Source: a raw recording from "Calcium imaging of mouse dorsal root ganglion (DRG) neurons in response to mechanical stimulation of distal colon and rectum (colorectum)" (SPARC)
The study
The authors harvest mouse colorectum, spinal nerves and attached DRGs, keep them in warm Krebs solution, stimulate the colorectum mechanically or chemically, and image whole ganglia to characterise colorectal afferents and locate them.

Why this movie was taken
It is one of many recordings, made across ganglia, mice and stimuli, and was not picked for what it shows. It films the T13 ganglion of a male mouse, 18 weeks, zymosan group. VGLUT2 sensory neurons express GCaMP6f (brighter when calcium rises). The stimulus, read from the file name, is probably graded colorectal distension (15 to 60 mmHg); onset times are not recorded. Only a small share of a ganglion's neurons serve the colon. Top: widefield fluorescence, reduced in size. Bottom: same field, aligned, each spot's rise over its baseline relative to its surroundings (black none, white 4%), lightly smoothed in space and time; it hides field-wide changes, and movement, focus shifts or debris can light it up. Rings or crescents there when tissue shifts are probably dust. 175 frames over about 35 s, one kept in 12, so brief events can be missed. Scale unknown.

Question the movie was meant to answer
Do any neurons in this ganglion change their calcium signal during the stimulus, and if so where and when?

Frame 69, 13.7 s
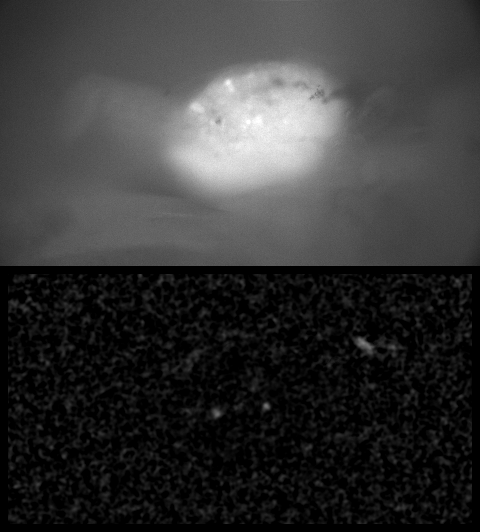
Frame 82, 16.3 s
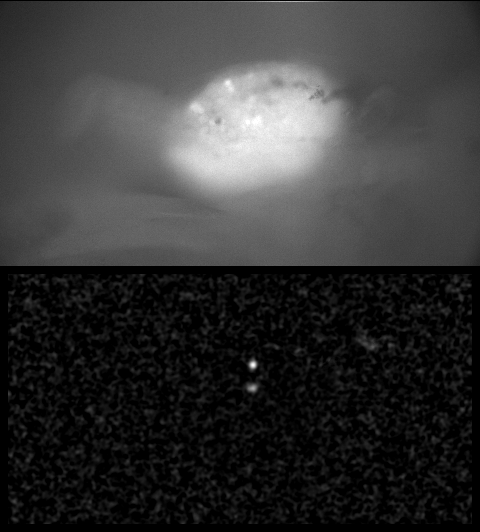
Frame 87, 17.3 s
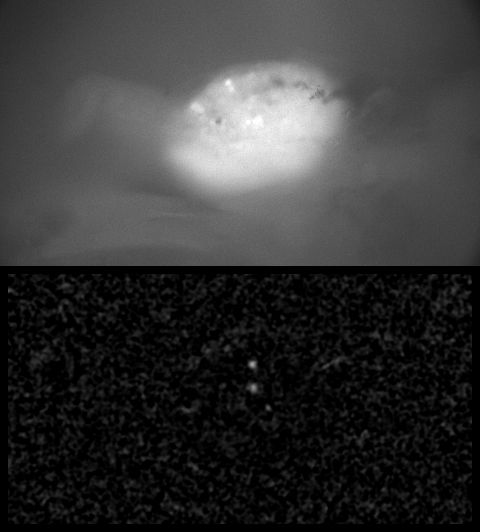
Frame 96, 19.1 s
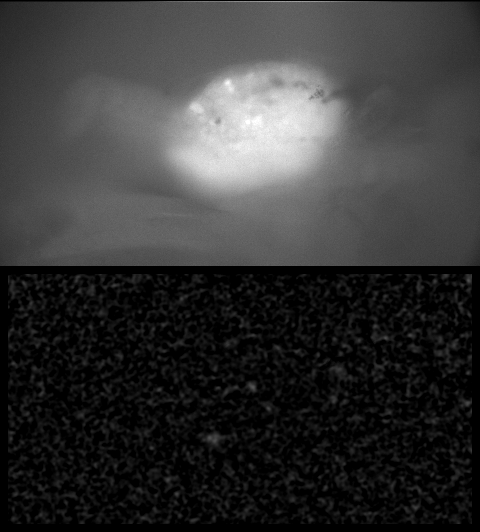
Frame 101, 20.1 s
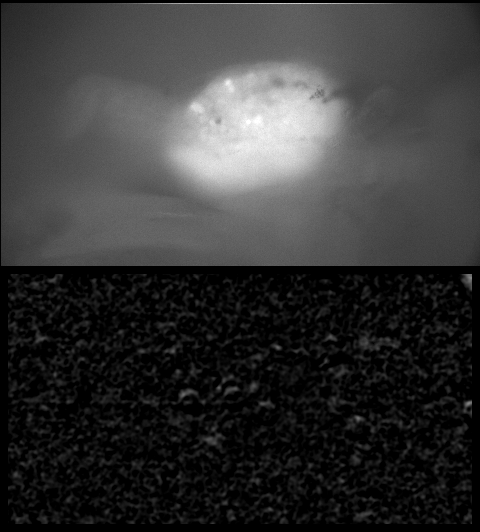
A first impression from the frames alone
Neighbouring neurons give clear calcium responses with different onsets and decays. Seen: the lower neuron rises from about 13.7 s, is held near 2% and declines slowly after about 17 s. The upper one starts near 15.1 s, peaks near 3.5% at about 16.1 s and is almost gone by 18.1 s. Both spots are compact, stay in place through the tissue reversal near 17 s, and have no dark partner. At 16.3 to 16.9 s the upper one halves while the lower one holds or strengthens, which one focus change could hardly produce. Established: somatic spikes admit calcium that GCaMP6f reports. Inference: the upper cell fired a burst or adapted quickly, and the lower fired more steadily. Two afferent types could be involved, but spontaneous firing remains open because stimulus onset is not recorded.

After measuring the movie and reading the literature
Two neighbouring gut-ganglion neurons flare with different timing
Two neighbouring nerve cells in a mouse ganglion wired to the gut really did brighten with different time courses, but one recording cannot tell whether gut stretch or the cells' own ongoing firing caused it.

No pressure log, stimulus-free control or repeat at this focus was available, so whether gut stretch caused these signals cannot be tested directly.

A T13 ganglion connected to the colorectum was filmed during probable distension. The first reader saw two neighbouring neurons brighten with different onsets and decays. Both of the two cells hold up. After independent re-alignment the upper reaches +4.3% at 16.1 s and the lower +2.35% at 16.7 s, while 600 control spots never exceed 1.13%. The lower half-rises at 13.9 s and half-falls at 18.5 s; the upper at 15.3 and 16.9 s. The upper drops from 4.7 to 1.8% while the lower stays at 2%. Neither has a dark partner, and both rises are in the single frames before any filtering of mine. The lower needs caution: 17% of its pixels are saturated and motion regression cuts its peak to 1.56%. One frame in 12 was kept, so faster events are lost.

The upper cell did not fire a single burst: ten peaks run from 6.4 to 27.1 s. Spikes are a fair reading, since single-spike transients usually exceeded 3% in the sister paper.

Tissue displacement gives an inferred clock. In three of four distension movies, from two mice, it climbs in steps near 6, 13, 19 and 25 s, matching the published four 5-s steps from 15 to 60 mmHg. On this clock the evidence splits. For an evoked response: neither cell exceeds controls before the first step; nine of ten upper-cell peaks fall in step windows; a shift test gives p=0.03 for the lower and 0.07 for the upper, uncorrected; and both are silent during shear in the same field. Against: neither follows pressure (p=0.18 and 0.32). The upper averages 1.59% in step 2, then 0.17 and 0.28%, although motion widens the limits there. Two of seven spots in the other mouse rise in steps 2 to 4 and fall at each release, so the method can see ordinary graded responses. This ganglion also has activity before displacement: one cell in two of three movies, another in one.

I therefore put a fading distension response and ongoing firing at nearly even odds. Different firing, calcium handling and afferent type cannot be separated at five frames a second. The nearest paper, PMC7991386, classes colorectal neurons by the steps they answer; diverse adaptation is already described. All that is left as new is the time course of two cells in one trial. A preference for intermediate pressure is possible but unlikely. The finding is real and ordinary; repeated trials with the pressure log would settle its cause.

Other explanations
1. Ongoing firing unrelated to distension (about 43%). For: this ganglion has activity before any displacement: cell N exceeds all controls before stimulus onset in 2 of 3 tested movies (other2 0.86, other4 0.78, but not main: 0.42), and cell a in other4 does so strongly (2.79). By contrast, 2 of 7 measured spots in other6, (211,278) and (226,264), rise in steps 2-4 and fall at each release (graded p 0.02 and 0.03), which U and L do not do. Against: neither U nor L is active before step 1, and L passes the on/off test.
2. Motion, focus or dust artefact: about 3% for U, about 10% for L. Against: no dark partner, low motion R2, dust crescents lie elsewhere. For L: saturated neighbour, slow tail, peak reduced by motion regression.
3. One cell plus scatter (under 3%): L precedes U by 1.4 s and holds while U halves.
4. Same firing but different calcium handling, depth or background dilution: open.
5. Two afferent types: cannot be told; 2 cells, 1 trial.

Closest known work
Nearest: PMC7991386 (opened): same preparation, indicator, stimulus and T13. Same: individual somata give transients to distension. Differs: it classes cells by which steps they answer. Left as new: only the time courses of these 2 cells, and the failure of both to follow the graded steps in 1 trial.
PMC6513768 (opened, passages): lumbosacral version; transients checked against intracellular spikes, single spikes usually over 3%, resolved up to 4 Hz. Differs: L5-S1; no onset/decay comparison found.
PMC6288476 (opened, passages): review; splanchnic muscular afferents adapt faster than pelvic ones and mesenteric afferents often adapt rapidly, so diverse adaptation is known. Differs: electrophysiology.
PMC5106201, PMC6529466, PMC6625980 (search abstracts only, not opened): DRG calcium imaging, the last two on spontaneous activity or awake mice; not colorectal.

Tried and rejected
- My own earlier claim that U fires before the first displacement: tested against 300 control spots and not supported (0.45 against 95% control 0.53). Withdrawn, as is N's early activity in the main movie.
- L as blur between two bright somata: flank does not dim, but saturation limits the test.
- Dust: crescent pairs lie beside other spots, not at U or L.
- U and L in the Lyr2 movies: displaced about 14 px, correlation about 0.65, different focus; silence there is weak evidence.
- Cell E in steps 3-4: plateau coincides with a dust patch, not counted.
- Edge spots (79,335) and (83,324) in other4 track the steps (graded p=0.03) but lie where motion could do this; not used as positive controls.
- other7: no clear staircase or cells.
- Searches for non-monotonic distension coding, spontaneous DRG activity and zymosan effects found no direct match.

